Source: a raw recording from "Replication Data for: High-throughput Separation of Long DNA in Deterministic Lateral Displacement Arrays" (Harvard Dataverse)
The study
The authors drive dye-stained, purified DNA of several lengths by pressure through PDMS micropillar arrays and measure where across the channel it leaves. There are no cells or enzymes; the motion is passive transport. The collection varies DNA length, concentration, pressure and device.

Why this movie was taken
It is one recording of the short-DNA series, at one pressure. 5 kbp fragments at 327 ug/mL (below the overlap concentration) run in 5x TE with 3% beta-mercaptoethanol and Pluronic, at 22 C. Sample is fed in along one side, beside DNA-free buffer. The view is the outlet region; flow is inferred to run bottom to top. Pillar pitch is about 18 um, gaps 2.8 um, row shift 1/50. Grey is widefield fluorescence of YOYO-stained DNA; pillars are unstained. 50 mbar, about 270 um/s in the gaps. 10x, 1.6 um/pixel; 220 raw frames 101.7 ms apart (100 ms exposure), 18.82 to 41.10 s of a 60 s recording. Flow start time is unknown. Moving DNA is blurred and pattern motion may be aliased; single molecules are not expected to be resolved. Contrast is fixed (gamma 0.7); brightness cannot be compared between movies.

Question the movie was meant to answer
How is 5 kbp DNA distributed across the array width at the outlet at this concentration and pressure, and is that distribution steady?

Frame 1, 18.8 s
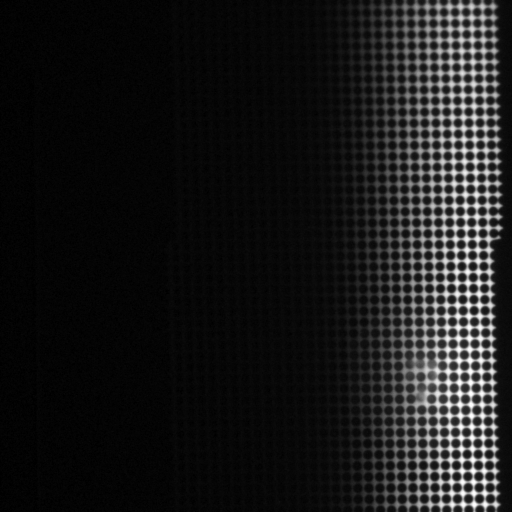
The system is a dense suspension of short, YOYO-stained DNA coils carried passively by pressure-driven buffer between unstained pillars. Each 5 kbp molecule is a flexible coil a few tenths of a micrometre across, far smaller than the 2.8 µm gaps. In other deterministic lateral displacement arrays, particles above a critical size are bumped along the tilted pillar lines, while smaller ones zigzag with the mean flow. For these gaps and this row shift, the usual empirical rule (PMC7770818) puts the cutoff near 0.6 µm, so isolated coils should mostly zigzag. The experiment tests where they leave at 327 µg/mL and whether that pattern is steady.

Here the DNA already fills a broad band along one side wall, but it is densest in the third and fourth spaces from the wall, about 45 to 60 µm in. The outermost space is roughly a quarter dimmer, and on the other side the DNA fades over about ten columns into nearly DNA-free buffer. The columns lean away from that wall along the inferred flow, so bumping should carry DNA off it. If this is the feed side, most DNA has moved little, but the thinner layer at the wall leaves room for partial displacement. The soft flank probably also reflects diffusion and dispersion. No stripes or waves are evident within the band. Haze overlying several pillars may be DNA above or below them, or stuck material; one frame cannot establish steadiness.

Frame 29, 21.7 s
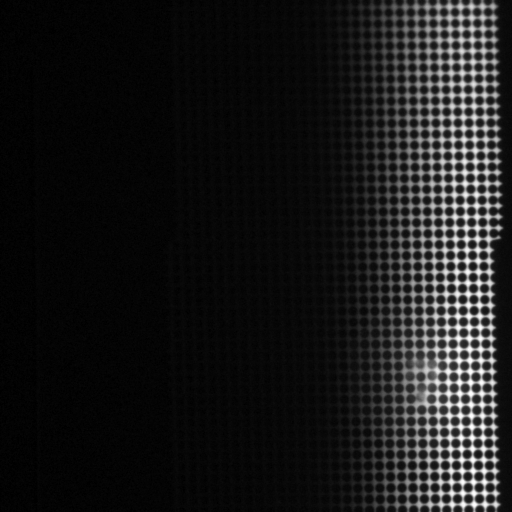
The DNA stream looks close to steady over these 2.9 s. Coils stay densest a few columns in from the wall and thin out across the same columns into buffer, with no stripes or large waves forming. The stream is nevertheless moving: density differences of only about 0.2 to 0.3% ride along the columns in the inferred flow direction, at very roughly 100 to 200 µm/s. Given the gap speed and how open the array is, the expected mean advance is about 90 µm/s, the same order, so DNA should move at least about 15 pillar rows in this time. The unchanged profile is therefore continually renewed by arriving DNA, although single molecules are not resolved. Coils this size would probably diffuse sideways only a few micrometres meanwhile, less than one pillar spacing, so the broad flank was most likely built up farther upstream.

The haze stays over the same few pillars, which argues against a passing aggregate. Adhered DNA or DNA held in a fixed defect above or below the pillars fits better. The neighbouring band shows no obvious diversion, so this spot does not visibly disrupt transport. Slow drift remains untested.

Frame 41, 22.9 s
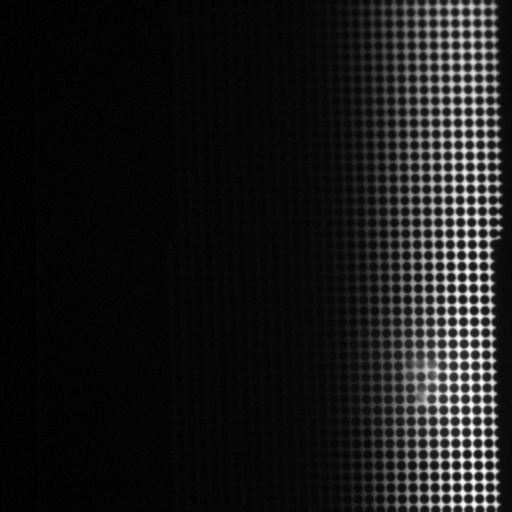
The DNA stream holds its shape over another 1.2 s, time enough for roughly six more pillar rows of transport by the earlier estimate. Coils remain densest a few columns in from the wall, the flank thins across the same columns, and no front, stripe or large wave passes through. The haze keeps its outline over the same pillars, which again favours trapped or adhered DNA.

The steady band also bears on how the coils travel. At the step in the side wall, the tilted array has drifted about one pitch inward and, as flow runs, a new outer column begins. DNA enters that column, so the coils are not all strictly bumped, since bumped particles would follow the tilt and clear the wall side completely. Yet the new outer spaces hold only about three-quarters as much DNA as the spaces three columns farther in. Diffusion alone should flatten the profile against an impermeable wall rather than thin it there. Most coils here probably zigzag with a weak net drift off the wall, although flow disturbed by the wall (PMC7770818) or a feed that does not quite reach it could also contribute. Slow drift of the band over tens of seconds remains untested.

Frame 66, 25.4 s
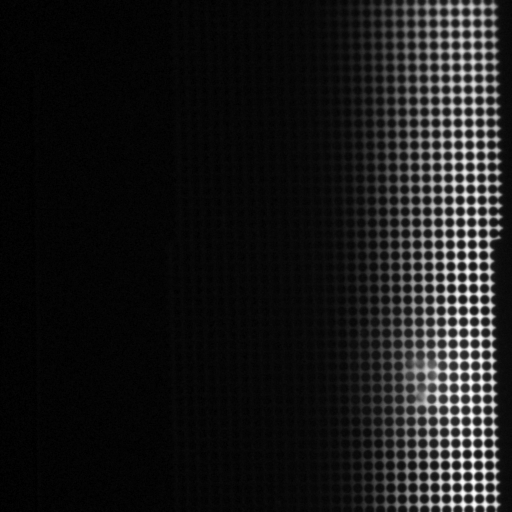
The DNA suspension keeps the same distribution for another 2.5 s, and its coils stay densest a few columns in from the wall, with only slight variation in the dim flank and no sustained shift. The haze also keeps its shape over the same pillars. By the earlier transport estimate, DNA has now advanced at least about 35 rows since the first frame, or roughly three-quarters of the view. Most of the DNA in view has therefore probably been replaced without altering the profile.

The lack of large stripes or waves also fits weak elastic effects. In other pillar-array experiments, longer or more concentrated DNA can form waves when stretched molecules store elastic stress, and DNA with a contour length shorter than the row-to-row distance formed none (PMC10893274). Here the contour is about 2 µm against 18 µm rows. By scaling from longer DNA, a dilute 5 kbp coil probably relaxes within milliseconds, or a few tens of milliseconds if crowding slows it, still faster than the 0.1 to 0.2 s between rows. It should therefore largely recover its shape from one pillar to the next. Faster fluctuations could be averaged out by the 100 ms exposure.

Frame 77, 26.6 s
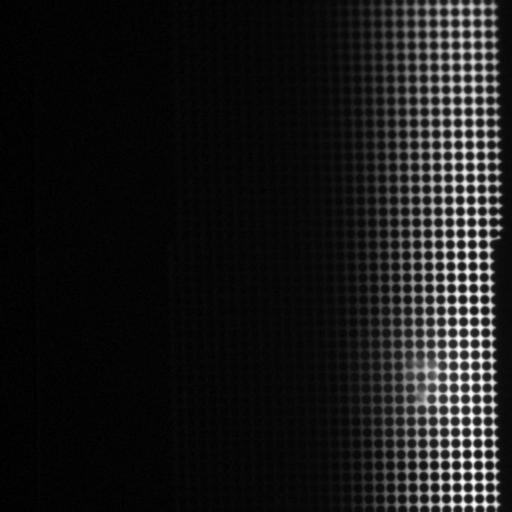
The DNA stream stays in the same steady state for another 1.2 s. Coils keep the same gradient toward the buffer, and the haze holds its outline over the same pillars. Any variation in the flank is no larger than frame-to-frame flicker. By the earlier estimate, at least about 41 rows of transport have now passed, nearly the length of the view, so fresh DNA is probably still arriving in the same distribution.

The flank's direction gives a further clue to the coils' path. Over the roughly 46 rows visible, the pillar columns drift inward by almost one pitch relative to the channel, yet the DNA flank leans inward by only about 2 to 5 µm, no more than the slight tilt of the channel itself in the view. That rules out bumping as the main mode. It does not rule out weak displacement: a drift of a tenth of the array tilt would shift the flank by under 2 µm here, too little to see, but by about 20 µm over each centimetre of array. Such a drift could thin the DNA beside the wall without visibly tilting the band.

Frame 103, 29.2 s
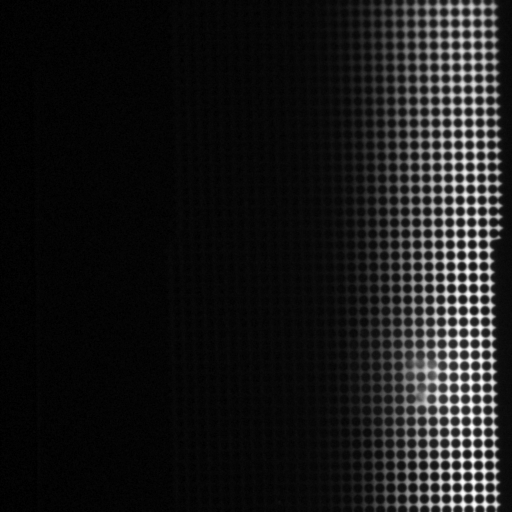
The DNA stream remains steady for another 2.6 s, with coils densest a few columns in from the wall and the flank thinning across the same columns, apart from flicker in its dimmest part. By the earlier transport estimate, at least about 54 rows of flow have passed since the first frame, more than the roughly 46 in view. Nearly all the mobile DNA has therefore probably been replaced at least once, although coils in slow fluid beside the pillars may lag. This suggests a steady supply of DNA from upstream, rather than the view simply retaining old DNA.

The haze neither spreads nor brightens relative to the stream beside it, and no tail of altered DNA density extends from it. Whatever holds this DNA is therefore not visibly capturing more molecules. Its persistence under illumination could mean little bleaching, or exchange with fresh DNA if the haze is fluid in a defect; these frames cannot distinguish them.

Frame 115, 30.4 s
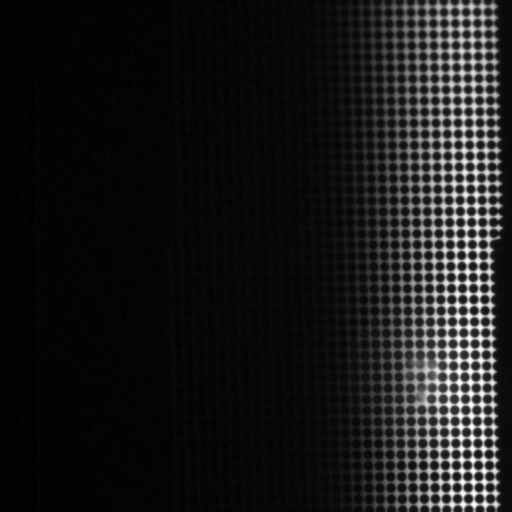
The DNA stream stays in its steady state for another 1.2 s, with the coils' profile and the haze both unchanged. By the earlier estimate this adds about six rows of transport, for at least roughly 60 since the first frame, still with no front, stripe or large wave.

The width of the flank helps to weigh its possible causes. With the display gamma undone, the DNA falls from 90% to 10% of its peak over about eight columns, or 140 µm. A free 5 kbp coil probably diffuses at about 2 µm²/s, so diffusion alone would need something like 13 minutes to blur an initially sharp edge that far. At the estimated mean advance of about 90 µm/s, that means roughly 7 cm of array. Unless the array is that long, dispersion from repeated splitting around pillars, or displacement of some coils, probably contributes too. A more viscous DNA stream could also widen the band by slowing relative to the buffer. A steady profile alone cannot separate these causes.

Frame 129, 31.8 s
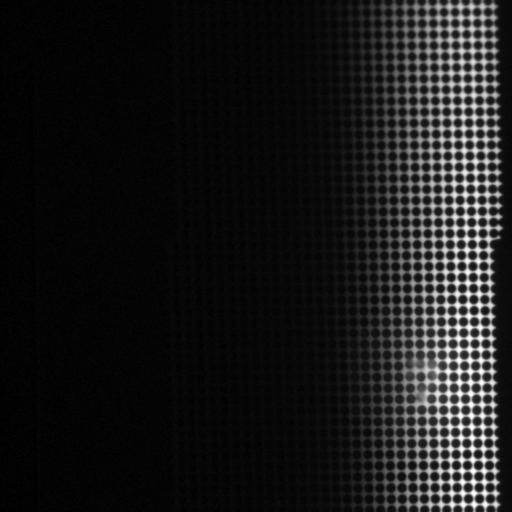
The DNA stream remains steady for another 1.4 s, or about seven more rows of transport by the earlier estimate. The coils keep the same gradient from wall to buffer, with only flicker in the dim flank, and the haze stays over the same pillars.

The loading concentration helps explain why the stream looks so smooth. At 327 µg/mL, 5 kbp DNA amounts to roughly 60 molecules per cubic micrometre, so undiluted coils would sit about 0.25 µm apart, close to their own size. Each gap therefore carries a crowd of molecules, and random differences in their number average out. The coils in the dense band, though below overlap, are probably crowded enough to raise viscosity and interact, so the isolated-coil cutoff used earlier is only a rough guide there. Even so, no visible instability develops, which fits short coils that entangle little and relax quickly.

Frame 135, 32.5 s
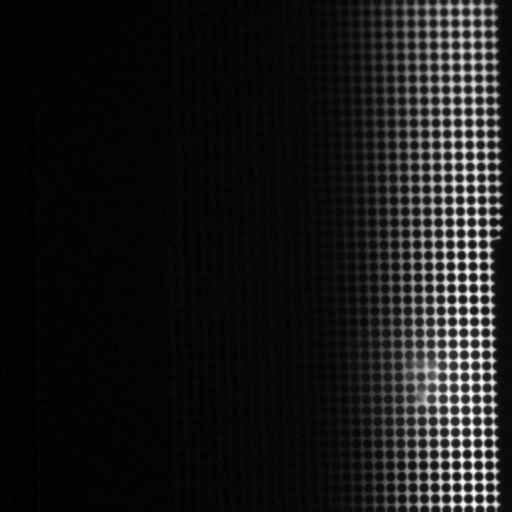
The DNA stream stays steady over another 0.7 s, or three to four more rows of transport by the earlier estimate. The coils keep the same gradient from the wall into buffer, the haze holds its outline, and the dim flank only flickers.

This short interval helps limit what the blur could be hiding. During one 100 ms exposure, DNA should move about half a pitch on average, and up to about one and a half pitches at gap speed. Concentration waves several pillars long, moving with the flow, should therefore still appear as bands even if their apparent motion were aliased. None appear, so the coils probably form no strong waves on that scale. Weak, pillar-scale or rapidly reversing fluctuations could still be averaged away.

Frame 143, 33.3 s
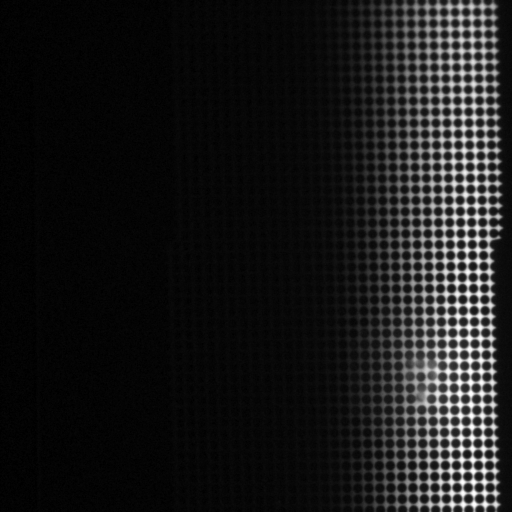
The DNA stream remains steady over another 0.8 s, about four more rows of transport by the earlier estimate and just over 70 since the first frame. The coils keep the same wall-to-buffer gradient, the haze stays over the same pillars, and the dim flank varies no more than it flickers between frames.

The gaps add a qualification to the earlier relaxation argument. Shear beside the pillars probably reaches several hundred per second, so even a coil that relaxes in a few milliseconds may deform slightly while squeezing through, then recover in the wider space beyond. Fully extended, 5 kbp DNA is only about 2 µm long, shorter than the gap and much too short to drape around a pillar. Brief stretching should therefore neither snag the molecules nor let stress build up from row to row, consistent with the smooth stream seen here, though individual coil shapes are not resolved.

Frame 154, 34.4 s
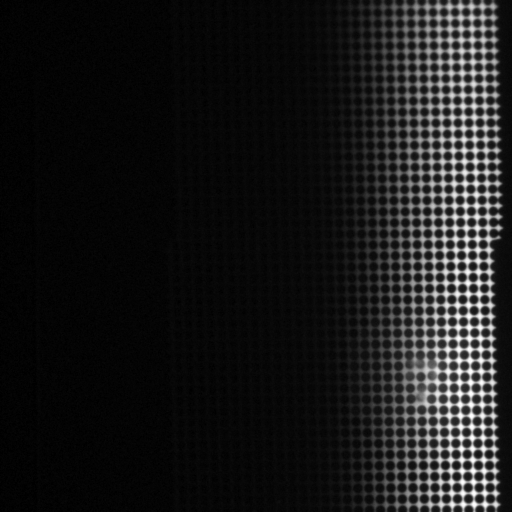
The DNA stream remains steady over another 1.1 s, or five to six more rows of transport by the earlier estimate and nearly 80 since the first frame. The coils keep the same profile across the array, the haze holds its shape over the same pillars, and the dim flank only flickers.

The shape of the profile also bears on whether the DNA has split into populations. If a substantial fraction of molecules, such as dimers or small aggregates, were fully bumped while the rest zigzagged, and the array were long enough to separate them, they should leave as a second band or shoulder on the buffer side. Instead, the DNA has a single maximum, three to four spaces from the wall, and falls off smoothly with no distinct second band in the buffer. Most molecules therefore probably behave alike, zigzagging with some spreading and perhaps a weak shared drift off the wall. A small displaced fraction could still be too dim to see, and intermediate displacement could blend into the flank. Diffusion across flow lanes could blend them further, so this test is not decisive.

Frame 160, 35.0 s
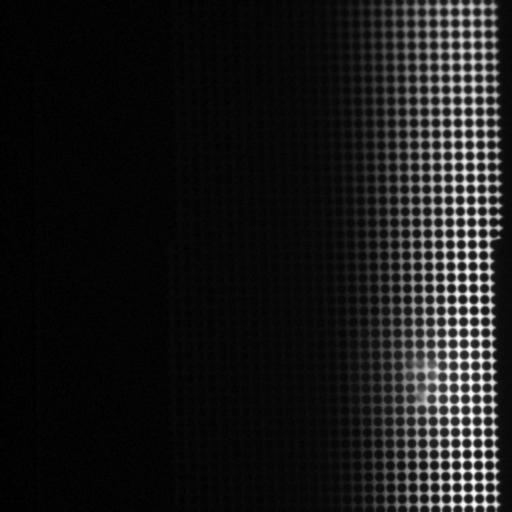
The DNA stream remains steady over another 0.6 s, about three more rows of transport by the earlier estimate. The coils keep the same profile across the array, the haze stays over the same pillars, and the dim flank only flickers.

This steadiness tests the supply more directly than the speed. At gap speed the Reynolds number is only about 0.001, so inertia is negligible and a modest change in driving pressure would alter how fast the fluid moves far more than which paths it follows. The band's width and position depend on how the inlet flow is shared between DNA and buffer, and also on speed, because slower coils have longer to spread: in companion recordings of the same short DNA the band is narrower at much higher pressure. A steady outlet profile therefore suggests that share and pressure were both roughly constant while this DNA travelled through, probably for a minute or more if the array is centimetres long. Small or brief changes in speed could pass unnoticed.

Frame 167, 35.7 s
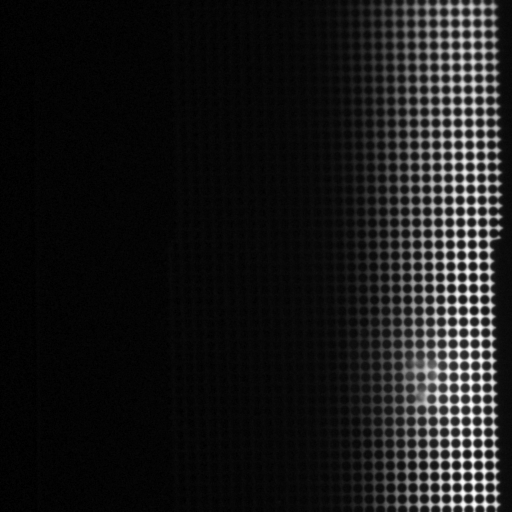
The DNA stream remains steady over another 0.7 s, or three to four more rows of transport by the earlier estimate. The coils keep the same profile across the array, the haze stays over the same pillars, and the dim flank only flickers.

Diffusion further qualifies the cutoff used to read this profile. With a row shift of 1/50, the flow lane that switches sides at each pillar is probably only about 0.2 to 0.3 µm wide in the gap, whereas a free coil would diffuse close to 1 µm in the roughly 0.2 s between rows. Lanes widen between gaps and crowding may slow the coils, but molecules probably still swap lanes often. Individual coils are therefore unlikely to hold a purely bumped or purely zigzag path. In other arrays the mean deflection varies continuously with particle size and changes with flow rate (PMC7559514), so even coils below the cutoff might be displaced partly. That favours one smooth band with its maximum shifted slightly off the wall, as seen here.

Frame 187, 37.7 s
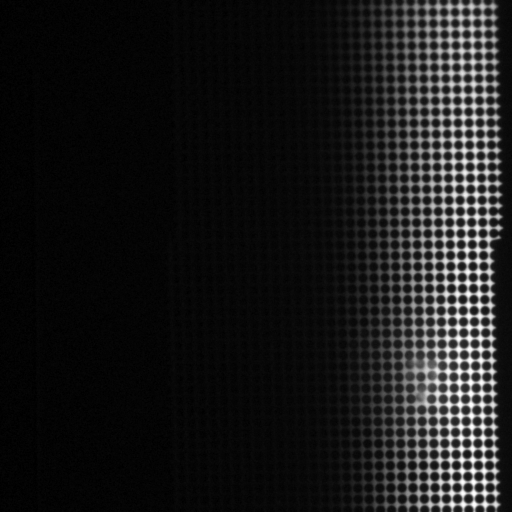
The DNA stream remains steady over another 2.0 s, or about ten more rows of transport by the earlier estimate. The coils keep the same profile across the array, and any variation in the dim flank is no larger than the flicker between frames.

The record now spans about 19 s, so slow drift can be judged. At least roughly 94 rows of transport, about two view lengths, have probably passed, and the flank has moved by no more than about 0.5 µm, a few hundredths of one pitch. The outermost space has also kept the same share of DNA relative to the peak to within about 1%, so the thin layer at the wall is part of the steady state rather than a passing gap in supply. The share of the inlet carrying DNA therefore probably stayed nearly constant while this material entered. A drift taking minutes could still escape notice.

The haze stays over the same pillars while DNA in the stream should have travelled at least about 1.7 mm, which further favours DNA held in place over a slow-moving aggregate.

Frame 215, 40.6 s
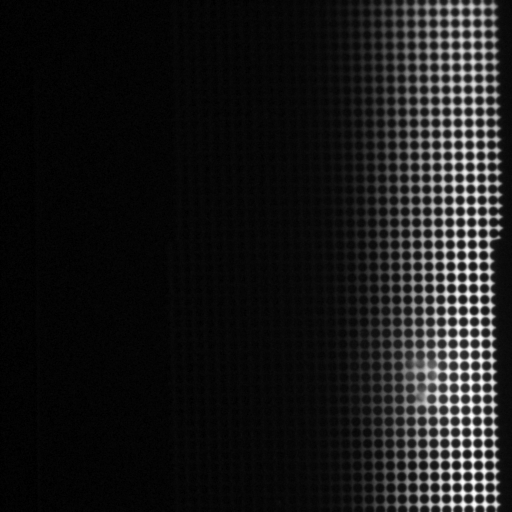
The DNA stream remains steady over another 2.9 s, or about fifteen more rows of transport by the earlier estimate. The coils keep the same profile across the array, the dim flank only flickers, and the haze stays over the same pillars.

Across nearly 22 s, then, the short DNA appears to leave along the side wall in one smooth, steady band, densest about 45 to 60 µm in from the wall, with no resolved waves. If that is the feed side, most coils probably zigzag, with diffusion and dispersion softening the flank and a weak net displacement thinning the DNA at the wall.

Two limits apply. The display gamma lifts dim signal, so the thin DNA on the buffer side and beside the wall looks denser than it is. Fluorescence also reports how much DNA is present rather than how much is flowing, so if the dense stream is more viscous and slower, band brightness would not map directly onto the amount leaving.

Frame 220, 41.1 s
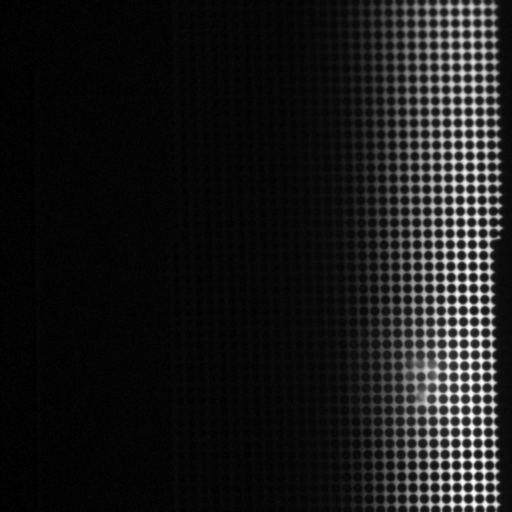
The DNA stream does not visibly change over the last 0.5 s, about two to three more rows of transport by the earlier estimate and at least roughly 110 since the first frame. The coils keep the same profile across the array, the dim flank only flickers, and the haze remains over the same pillars.

The recorded window therefore ends with DNA transport still in the state in which it began: one smooth band along the side wall, densest three to four spaces in, with no sustained drift or resolved waves over 22 s. Behaviour before and after this window is not tested. The band's position fits mainly zigzag transport with some net displacement off the wall if that wall is the feed side, but one pressure and concentration cannot separate diffusion, dispersion, viscous widening and weak displacement. Comparing the inlet profile, and a more dilute run at the same pressure, would help: viscous widening should shrink on dilution, while diffusion would remain, and slower flow should give diffusion and any lateral drift between lanes longer to act.

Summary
Pressure-driven buffer carries short, YOYO-stained DNA coils between unstained pillars. In deterministic lateral displacement, large particles are bumped along the tilted pillar lines, while small ones zigzag with the mean flow. A 5 kbp coil is probably smaller than the roughly 0.6 µm isolated-particle cutoff (rule in PMC7770818), although crowding and diffusion make that cutoff only a rough guide.

At 18.8 s the DNA already formed a broad band along one side wall. It was densest in the third and fourth spaces from the wall, about 45 to 60 µm in, was roughly a quarter lower in the outermost space, and faded over about ten columns into nearly DNA-free buffer. The same profile persisted at 26.6, 32.5, 35.0 and 41.1 s, and the flank moved by no more than about 0.5 µm. Faint density differences of about 0.2% rode along the columns in the inferred flow direction at very roughly 100 to 200 µm/s, so arriving DNA kept renewing the band; at least about 110 rows of transport probably passed. No regular waves appeared. This fits short coils that relax between rows: in related arrays, DNA shorter than the row spacing formed no waves (PMC10893274). A hazy patch stayed over the same few pillars throughout.

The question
The movie answers this partly. At this concentration and pressure, 5 kbp DNA occupies one smooth band near the side wall, with its maximum three to four spaces in and no resolved second band, and most of the remaining width is nearly DNA-free. The frames at 18.8, 26.6, 32.5, 35.0 and 41.1 s show that this distribution is steady for 22 s. Fast fluctuations and behaviour outside this window remain untested. Brightness, under display gamma and uneven illumination, does not give exact concentration or DNA flux. If this wall is the feed side, most coils probably zigzag, but the thinner DNA at the wall suggests a weak net displacement. Without the inlet profile, its size cannot be separated from the feed pattern, diffusion or viscous widening.

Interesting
First, DNA is thinner right at the wall, most clearly in the new outer column after the wall step. In a companion recording at the same concentration but 1000 mbar, the same outermost spaces are the brightest, so illumination does not explain it. At 20 mbar and tenfold dilution they hold only about 55 to 65% of the peak, which lies five to six spaces in, although at 10 mbar the thinning is milder. Slow flow may let coils swap lanes and drift partly with the tilt; in other arrays mean deflection also changes with flow rate (PMC7559514). A different feed share at each pressure could mimic this. The flank runs nearly parallel to the channel, which excludes bumping as the main mode but not a drift of about a tenth of the tilt. Confidence is moderate; imaging successive positions from inlet to outlet would test it.

Second, the haze appears over the same pillars in companion recordings at 10 and 20 mbar, with a similar brightness relative to the local stream despite tenfold dilution. At 500 and 1000 mbar, where the narrower band barely reaches those pillars, it nearly disappears. It is therefore probably a fixed defect above or below the pillars, filled with DNA exchanging with the stream, rather than permanently adhered DNA. Removal by faster flow remains possible; photobleaching recovery would test it.

Third, the DNA band near the wall looks about a fifth dimmer downstream than upstream. A similar fall appears at 500 mbar, where coils have little time to spread, and in the DNA-free region, so uneven illumination is the likely cause. Filling the array with uniform dye would confirm it.

